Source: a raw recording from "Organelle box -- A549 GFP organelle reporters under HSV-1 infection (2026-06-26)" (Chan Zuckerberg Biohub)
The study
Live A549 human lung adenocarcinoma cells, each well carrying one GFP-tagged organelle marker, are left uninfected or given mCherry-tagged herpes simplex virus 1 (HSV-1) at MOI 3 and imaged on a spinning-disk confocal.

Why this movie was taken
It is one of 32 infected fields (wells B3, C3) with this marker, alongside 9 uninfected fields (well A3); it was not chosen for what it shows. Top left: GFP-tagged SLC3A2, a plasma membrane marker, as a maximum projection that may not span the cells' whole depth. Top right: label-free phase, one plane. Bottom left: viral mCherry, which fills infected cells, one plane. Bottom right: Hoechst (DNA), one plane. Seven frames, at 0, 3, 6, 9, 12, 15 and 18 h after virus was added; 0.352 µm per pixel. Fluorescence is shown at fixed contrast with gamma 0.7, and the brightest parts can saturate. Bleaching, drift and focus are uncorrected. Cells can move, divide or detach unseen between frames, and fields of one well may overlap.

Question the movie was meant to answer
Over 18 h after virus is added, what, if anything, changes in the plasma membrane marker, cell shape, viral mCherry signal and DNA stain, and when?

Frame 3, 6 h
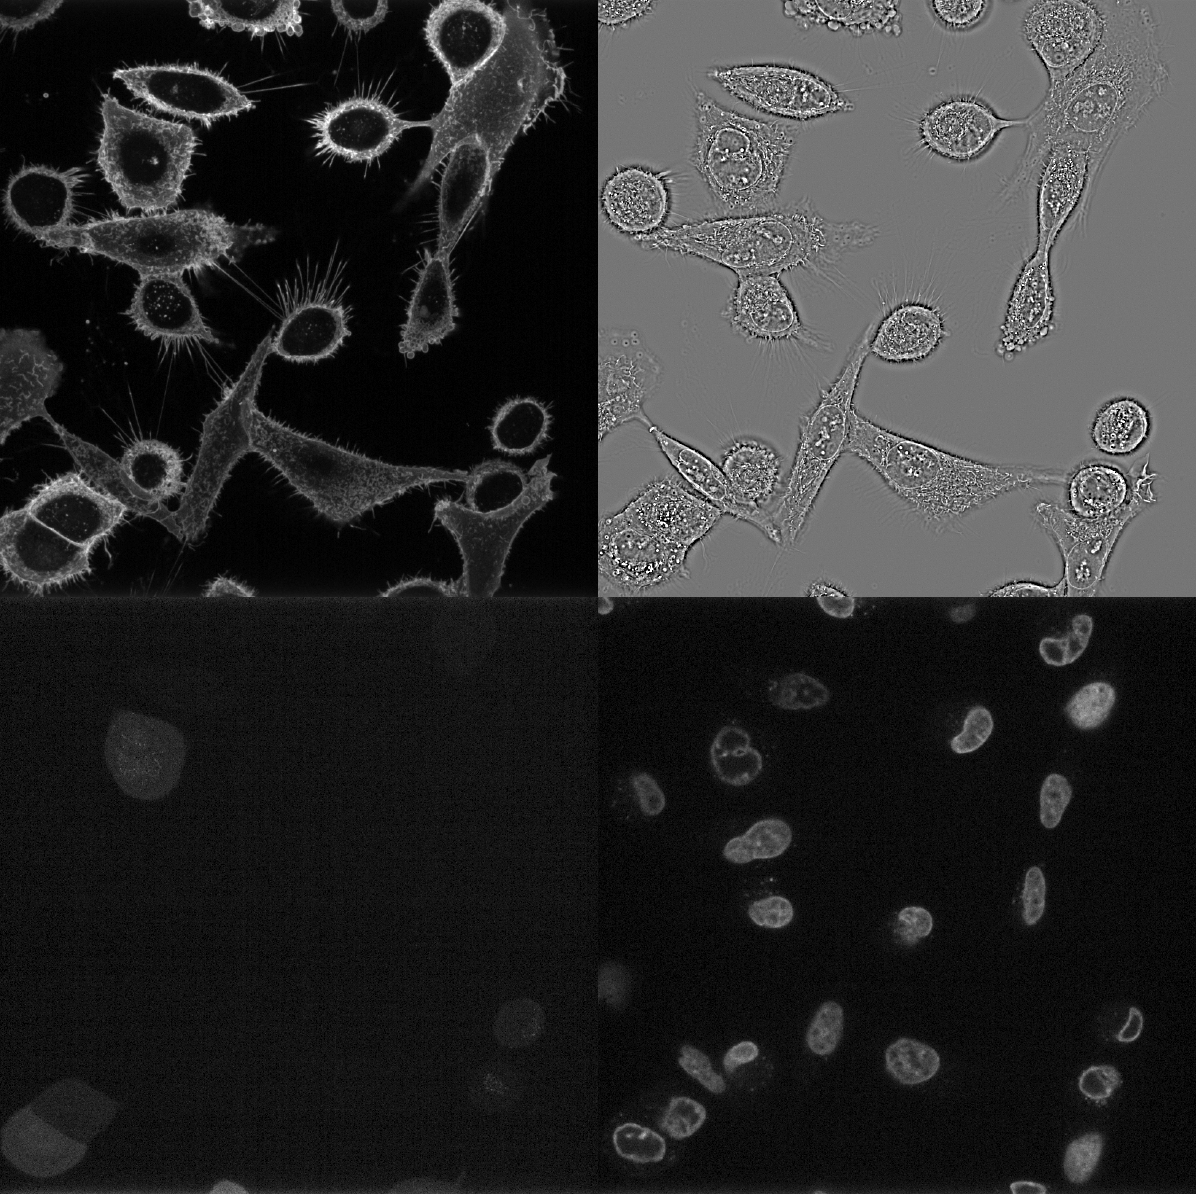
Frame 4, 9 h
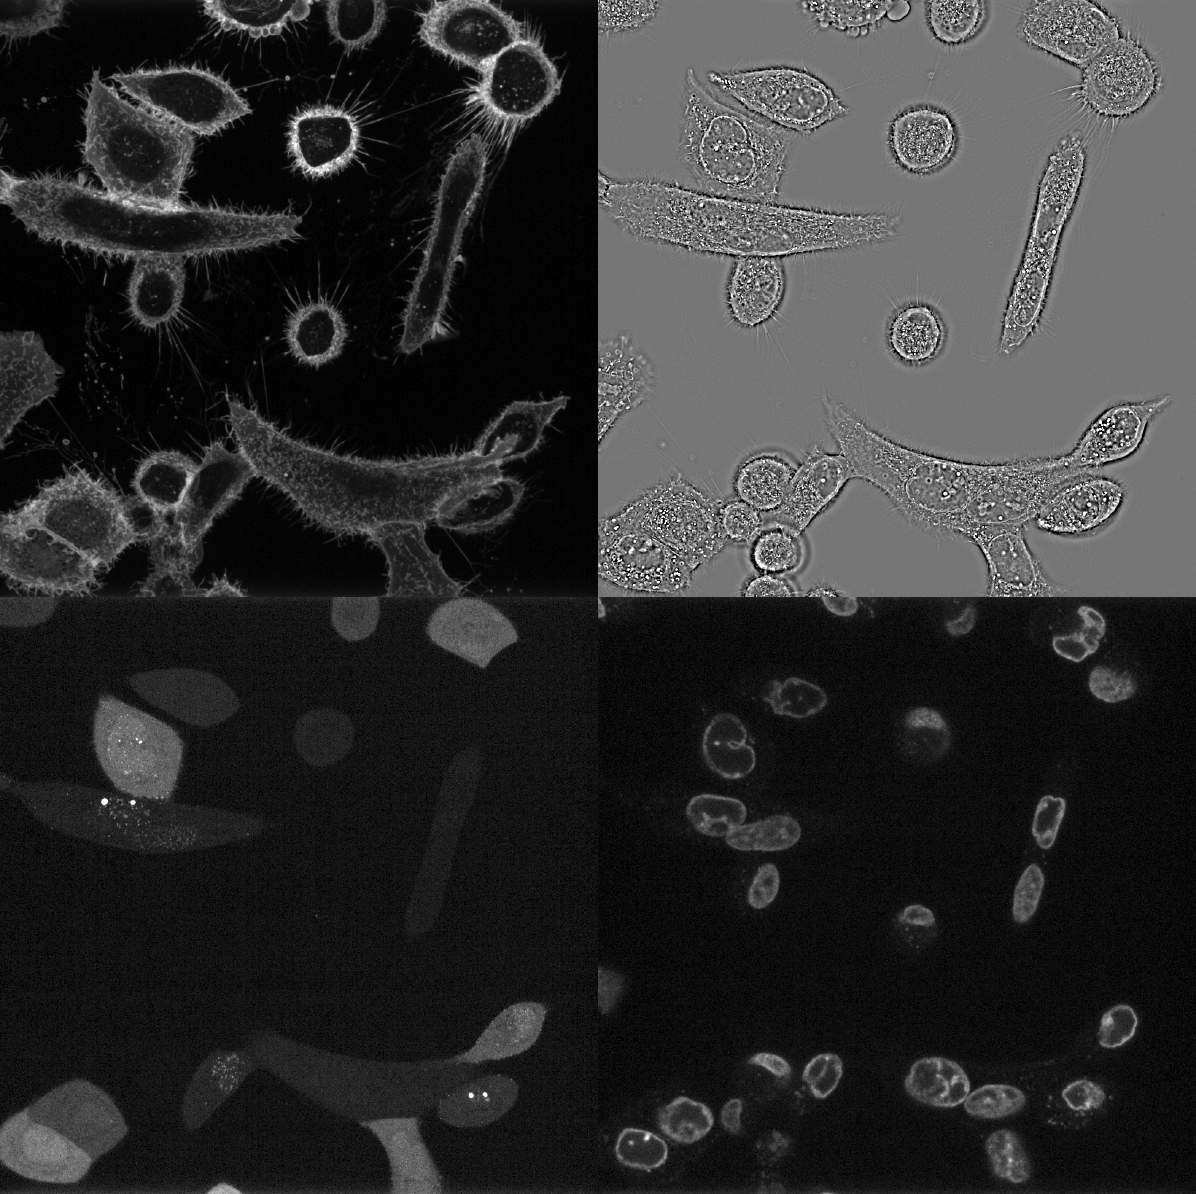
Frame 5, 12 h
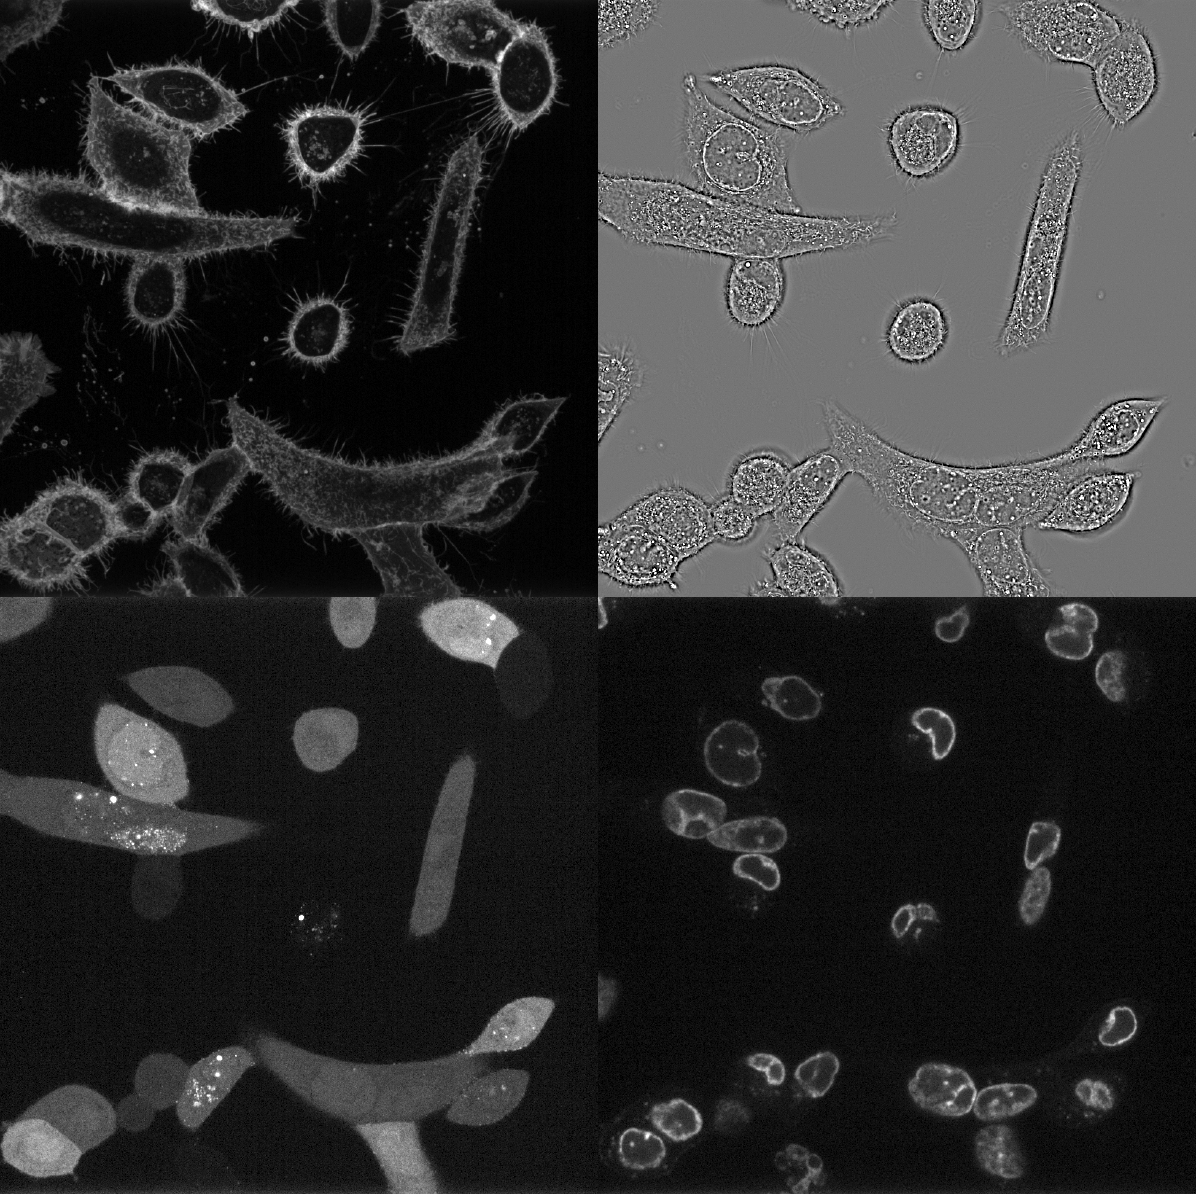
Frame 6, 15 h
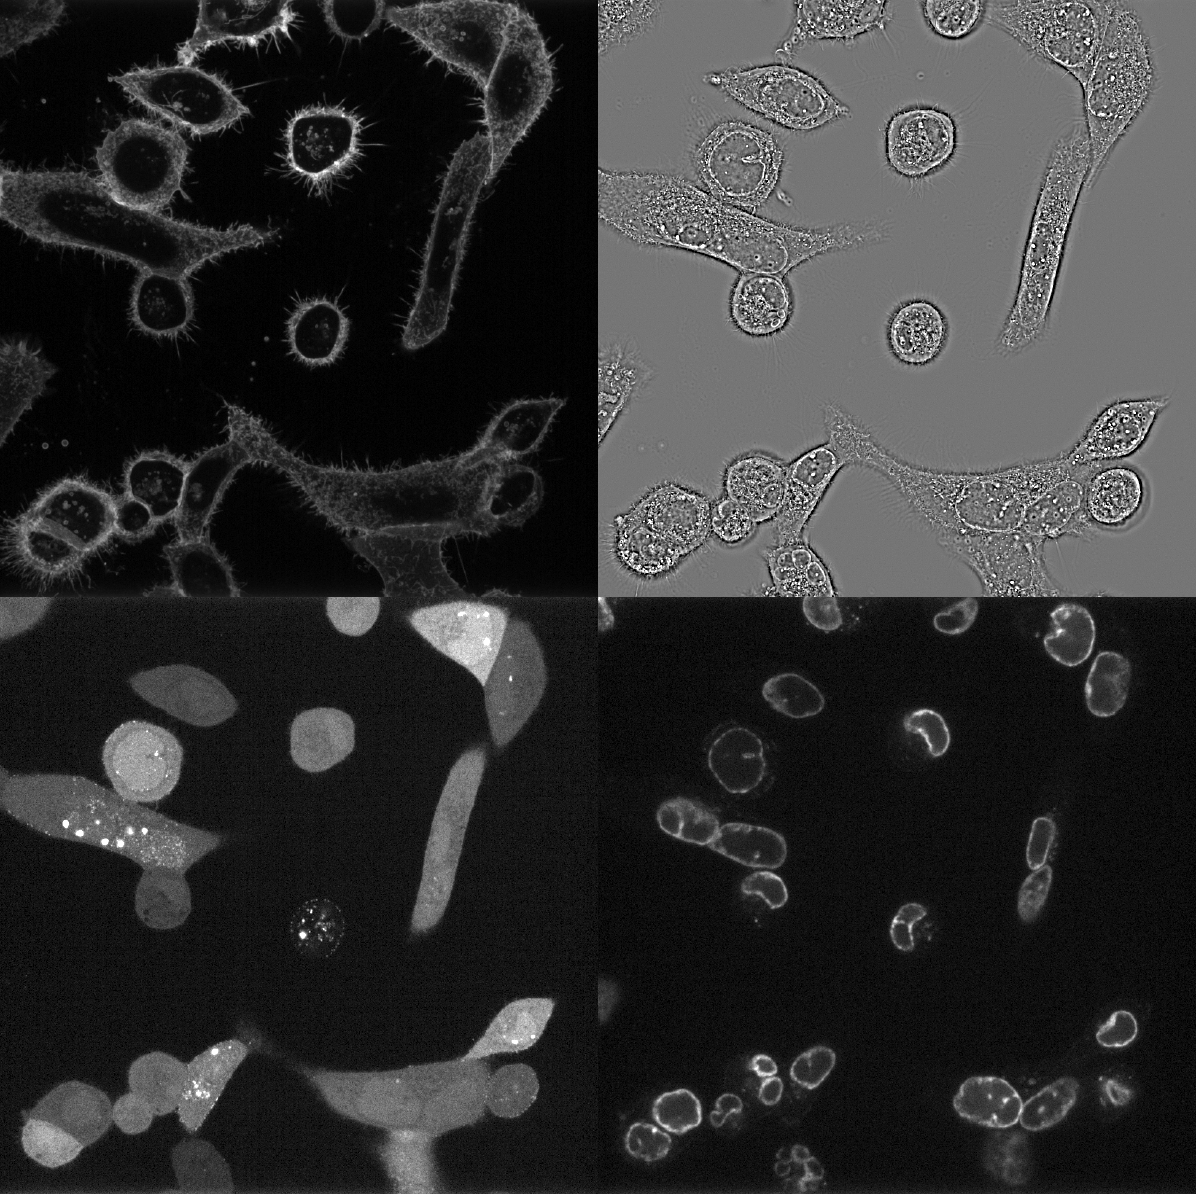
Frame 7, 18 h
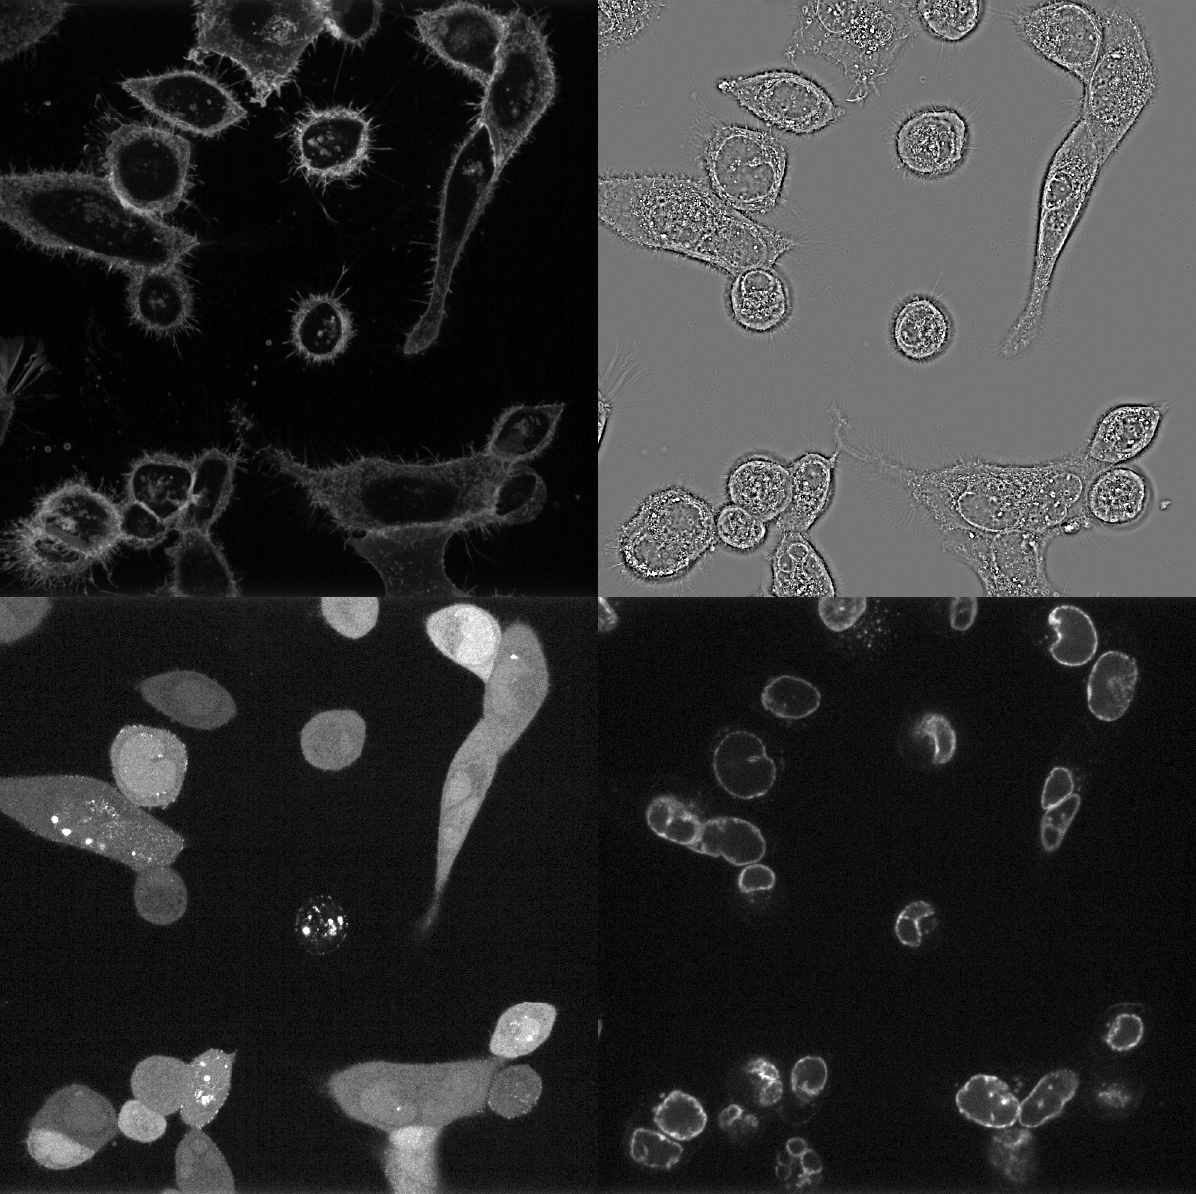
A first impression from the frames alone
A cell accumulates bright viral mCherry puncta with almost no diffuse reporter. Seen: puncta appear by 12 h, multiply around the perimeter by 15 h and enlarge by 18 h over only a weak haze. Neighbours instead fill with diffuse mCherry, and this nucleus has rimmed, partitioned chromatin. Inference: the cell may have leaked soluble reporter, have an unusual expression or aggregation state, or have bound or engulfed particles from outside. The dissociation of puncta from diffuse signal is not explained by simple late expression.

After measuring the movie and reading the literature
One infected cell shows spotted, not diffuse, viral red
In 1 of 59 red cells counted at 18 h, the viral red label sits mostly in bright dots inside the cell and at its edge, with roughly eight times less even red than in filled neighbours; the cause is untested.

The observation stands; its cause is untested. One rounded cell has no red signal through 6 h, a speck at 9 h, and growing bright puncta from 12 to 18 h. With one detector across four infected fields, 1 of 59 red nuclei at 18 h had strong puncta with low haze, 6 had puncta plus fill and 52 were filled; 0 of 56 uninfected nuclei were red. Measured alike, the target's haze is 2.4, 7.5 and 11.0 at 12, 15 and 18 h, about 17, 9 and 8 times below the median of its field. So 'almost no diffuse reporter' is fair at 12 h, and 'much less' is fairer at 18 h.

Could the imaging produce this? Red is a single plane, not a projection, so diffuse signal elsewhere in depth is not strictly excluded; yet sharp puncta and low haze share that plane in three frames. Saturation hides the true spot brightness, and blur from spots may raise the haze. Bleed-through is unlikely. GFP is a projection and was used only for outline and correlation.

The chromatin rim and lobes are common among infected neighbours, unlike the evenly stained uninfected nuclei, so infection is very probable. In one plane a blob appears inside a Hoechst-rimmed lobe, with juxtanuclear clusters and dots along the cell edge. That resembles virion-protein placement. But the quantitative rim test is also passed by 15-20% of random points in this cell, so nuclear position is an impression.

My leading explanation, at 38%, is mCherry on a structural viral protein, perhaps from a minority genotype. The nearest opened paper describes capsid-tagged and filling pseudorabies reporters giving punctate, filled and mixed cells; tagged VP26 of HSV-1 forms nuclear aggregates and enters virions. Weak edge dots on three unfilled cells of C3_11 hint at released labelled particles, though a stricter count missed them.

A single virus whose reporter clumps to different degrees is nearly as likely, 32%. Three cells in other fields began dim and punctate and then filled, so this cell may be an extreme or slow member of one continuum. Particle uptake remains possible at 17%. Leakage is unlikely, since there was no diffuse signal to lose.

The record names neither strain nor fusion and has no paper. Claims cover these four infected fields only. A red and DNA z-stack, VP5 staining, and plaque-picking or sequencing of the stock would decide. Practical value is modest: scoring infection by diffuse mCherry alone could undercount a rare cell.

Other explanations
1) One virus genotype, with mCherry (free or fused) aggregating or processed differently in some cells, this cell being an extreme or delayed case, about 32%. For: three dim punctate cells later fill; 6 of 59 are mixed; the target's haze rises from 2.4 to 11.0. Against: it remains 8 times below its field's median at 18 h, and 52 of 59 red cells lack strong puncta, bright ones included. Edge dots are not an obvious product of aggregation.
2) Uptake or binding of mCherry-bearing particles or debris, with lysosomal build-up, about 17%. For: unfilled C3_11 cells carry edge dots; mCherry can persist in lysosomes (PMC3931630, abstract only). The nuclear position of the blob, which would argue against this, is unproved. Against: target edge dots (median excess 16) and inner spots (53) are far brighter than C3_11 edge dots (4-5).
3) Glycoprotein-like fusion (compare gC-mCherry, PMC7948757), about 8%. Fits cytoplasmic and edge dots; fits a nuclear blob poorly, if it is nuclear.
4) Leak of soluble reporter, about 3%. No diffuse signal existed at 6 or 9 h; membrane outline stays sharp.
5) Focus, saturation or bleed-through, about 2%. Sharp puncta and low haze share one plane in three frames; no channel correlation; controls blank.

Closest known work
PMC3116869 (opened in passages), nearest: pseudorabies VP26-mRFP gives nuclear label then cytoplasmic puncta; a second virus fills cytoplasm with red; dual-infected cells carry puncta plus the second virus's filling reporters. Differs: deliberate two-virus design, another herpesvirus, rat neurons. Left as new: only that a reporter described as cell-filling gives one lasting punctate cell in 59 here, cause unknown.
PMC3432071 (opened in passages): fluorescent VP26 in HSV-1 forms nuclear aggregates and enters secreted virions. Differs: known capsid fusions, no filling reporter.
PMC7948757 (opened in passages): eYFP-ICP0/gC-mCherry HSV-1; late juxtanuclear then surface mCherry in rounded cells. Differs: known glycoprotein fusion; no nuclear blob in the passages read.
Search openings or abstracts only: PMC12716837 (eYFP-VP26/gM-mCherry HSV-1); PMC9431706 and PMC5138200 (few HSV-1 genomes expressed per cell); PMC3931630 (mCherry released from fusions in lysosomes).

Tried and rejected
Measurements against my reading: (a) the Hoechst rim test for a nuclear blob (12 of 12 directions) is met by 15, 19 and 20% of random points at 12, 15 and 18 h, so it is withdrawn as proof; (b) like-for-like haze contrast is about 8-17 times, not the 20-60 times given by unequal masks; the nuclear-region median of the target in a check was 12.1; (c) three dim punctate cells later fill; (d) C3_11 edge dots are weak, near threshold, and were not scored by the stricter rule (0 'negative with dots'), although the looser one gave 5-9 dots near these nuclei and dark-area dots rose to 18-26 per frame there at 12-18 h against 0-4 in controls; C3_10's two unfilled nuclei had only 2-3 dots; (e) dark-area dots at 0-3 h are 3-6 per infected frame and 0-7 in controls, so no input particles could be shown.
Also: a check returned nothing and was redone as a check. Spot-to-haze ratios in a check used fixed positions on moving cells and were not used. The nuclear/perimeter split in a check is approximate because the projected GFP mask is wider than the cell body.

